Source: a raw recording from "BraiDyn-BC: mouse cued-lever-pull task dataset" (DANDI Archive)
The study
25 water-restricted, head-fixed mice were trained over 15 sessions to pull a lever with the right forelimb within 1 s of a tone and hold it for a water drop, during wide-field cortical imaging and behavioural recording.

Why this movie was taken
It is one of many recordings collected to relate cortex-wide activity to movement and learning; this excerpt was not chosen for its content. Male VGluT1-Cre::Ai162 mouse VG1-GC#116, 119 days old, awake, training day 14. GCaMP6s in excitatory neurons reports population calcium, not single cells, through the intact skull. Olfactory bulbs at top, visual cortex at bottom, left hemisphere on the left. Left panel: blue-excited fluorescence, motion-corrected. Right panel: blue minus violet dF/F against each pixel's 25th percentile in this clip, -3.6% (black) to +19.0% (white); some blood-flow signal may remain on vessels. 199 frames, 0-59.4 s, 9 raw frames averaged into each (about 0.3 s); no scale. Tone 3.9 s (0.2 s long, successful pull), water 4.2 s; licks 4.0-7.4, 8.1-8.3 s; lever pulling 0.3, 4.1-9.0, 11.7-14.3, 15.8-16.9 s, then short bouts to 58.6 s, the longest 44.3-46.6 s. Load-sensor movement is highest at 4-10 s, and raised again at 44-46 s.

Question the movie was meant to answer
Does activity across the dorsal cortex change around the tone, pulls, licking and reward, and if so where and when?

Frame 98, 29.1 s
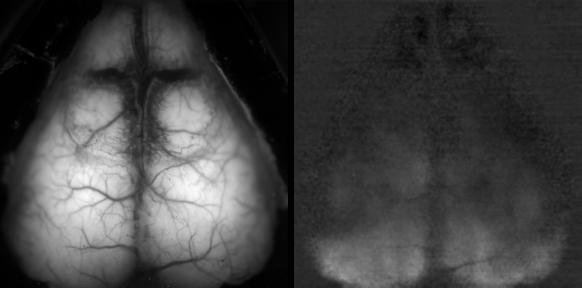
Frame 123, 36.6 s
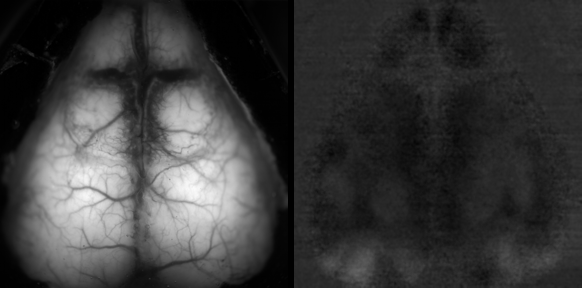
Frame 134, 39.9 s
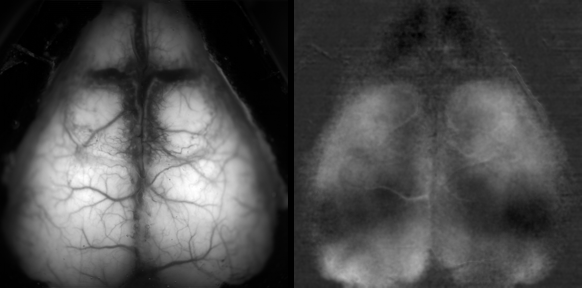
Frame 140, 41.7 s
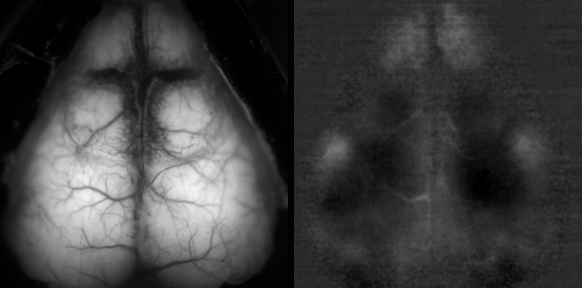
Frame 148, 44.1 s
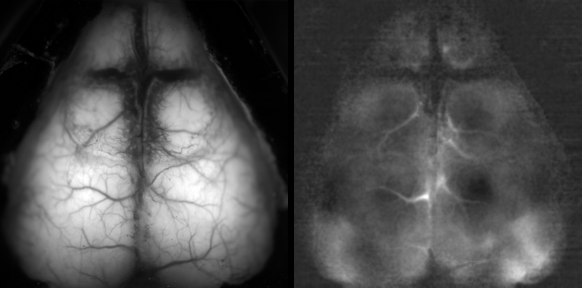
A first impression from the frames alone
Paired frontal troughs appear around or shortly after several brief uncued bouts. Seen: matching frontal patches lie at or below reference at 23.7, 35.4, 49.2 and 59.4 s, about 0.6-1.1 s after the bout onsets at 23.1, 34.8, 48.4 and 58.3 s, and weakly at 37.2 s around the 37.1 s bout. Somatosensory cortex is active in several of these frames. This is the opposite of the cued pull, where frontal cortex brightens strongly. Counter-example: frontal cortex is slightly raised at 32.1 s after the 31.6 s bout. Inference: local inhibition or reduced drive after an unrewarded movement; delayed blood-flow signal could produce the same sign.

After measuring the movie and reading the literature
Some brief lick-free pulls precede frontal dips
In one clip from one mouse, both sides of frontal cortex dimmed slightly about half a second to one and a half seconds after 6 of 11 brief uncued pulls, often while body-sensing cortex was bright, but the dip is small, depends partly on the blood-flow correction and did not repeat cleanly in five other movies.

Tests that cannot be run here come first: raw violet at 30 Hz, face video, interneuron imaging and more sessions. The quiet-epoch and plain-average tests came out weak.

Seen: lateral frontal cortex dips bilaterally below -1% within 1.5 s of 6 of 11 brief, uncued, lick-free bouts in the main clip (one at the clip's end), reaching -1.1 to -2.7%. Left and right agree (r=0.98) and off-brain is flat. Somatosensory cortex is bright in some of these frames (49.2 and 59.1 s) and not in others (24.0, 35.7 s). Images are in a check.

Time-locking: a circular-shift test gives p=0.002, 0.004-0.026 leaving out any bout, and all 9 frames below -1% after 21.5 s fall in post-bout windows covering 31% of the time, though those windows were set after looking. Against: a quiet-epoch null gives p=0.06, a plain average p=0.2, and visual cortex is low too. Part of the dip is return from a small pre-bout rise.

Could processing make it? The right panel is a plain blue-minus-violet subtraction, averaged over 0.3 s, with a within-clip baseline. The sign "below reference" depends on that baseline. The quiet-epoch result weakens from p=0.02 with blue alone to 0.06 and 0.27 as violet weight goes to 1 and 2, yet large falls at 24.0, 29.4 and 49.5 s survive. One excerpt of one session was looked at, and the finding was picked from it.

Repeats: 0 of 5 other movies show the focal dip cleanly; 7 of 18 brief lick-free bouts there go below -1%. Mouse #129 shows a cortex-wide undershoot and is low before bouts too.

Why: within main, bout length separates best: brief -0.9%, longer +1.9% (9 vs 5, p=0.002), all without licks. Across movies licking goes with frontal brightening (+3.3 vs +0.9%, 22 vs 39 bouts), but the matched within-mouse comparisons are not significant and post-minus-pre shows no lick effect. Reward is unresolved: failed cued pulls end up in 4 of 4 in two mice and down in 7 of 8 in another that started high. My inference is that small movements do not recruit this field and it settles at or slightly under quiet level. Local inhibition is untested.

The source text reports MOs returning to baseline after pulls, no trough. The nearest known result is suppression of superficial whisker motor neurons during whisking. What is new is one clip's sign and timing.

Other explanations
1. Blood-flow residue or subtraction (0.25 as main cause). For: quiet-epoch p goes 0.02, 0.06, 0.27 as violet is subtracted with slope 0, 1, 2; slope 2 leaves -0.3 and -0.8% at 33.0 and 35.4 s and abolishes 37.2 s; at 49.5 s violet is +0.4%, deepening the corrected dip; vessels brighten at 48.3 s. Against: blue alone is -1.4 to -2.2% at five troughs and -1.1% at 59.4 s; slope 2 leaves changes of -2.7 to -4.8% at 24.0, 29.4, 49.5 s; the dip is brief and diffuse. Violet is inferred from an 8-bit panel.
2. Ongoing fluctuation, coincident or quiet-state baseline (0.2). For: quiet-epoch p=0.06, plain average p=0.2, low pre-bout frontal in other3/other6. Against: leave-one-out p<=0.026, 9 of 9 frames in post-bout windows.
3. Active local inhibition, or whisking/sniffing-linked suppression (0.15, may overlap the best account). For: olfactory bulb brightens with bouts. Untested: no whisker, sniff or interneuron signal.
4. Motion or display artefact (<0.05).

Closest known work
Nearest in mechanism: PMC5196025 (opened), mouse whisker motor cortex: superficial neurons hyperpolarise and 67.6% of units fire less during whisking; deep neurons rise briefly then return. Same: frontal motor field falls with movement. Differs: single cells, whisking, no lever.
PMC12307678 (opened): same dataset; MOs returns quickly while MOp/S1 stay up; no trough.
PMC8285666 (opened): widefield and spikes, transient orofacial suppression when licks are withheld; whisker-evoked, faster.
PMC9671502 (opened): motor cortex inhibition about 5 s before self-initiated pulls, not after.
PMC7332290 (opened): anterolateral motor widefield signal tracks lick bouts with body movement; no dip in passages read.
PMC10255067 (opened): lick-field neurons prefer licking to forelimb movement; some suppressed.
PMC12871110 (opened): spontaneous forepaw movements; no dip in passages read.
Left as new: only the sign and timing after brief lick-free pulls in this clip.

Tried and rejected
Clipping as cause: rejected. A dip after every pull: rejected by main's longer bouts, other5 and other6. Reward as the necessary condition for frontal brightening: rejected, since 4 of 4 failed cued pulls in other3/other4 brighten; a reward effect in general is not rejected (other2, 7 of 8 fall). Lack of licking as the explanation of the main dips: withdrawn, all those bouts are lick-free. Full explanation by violet: not established either way. My earlier statement that the dip is larger in blue alone was not general (false at 49.5 s).

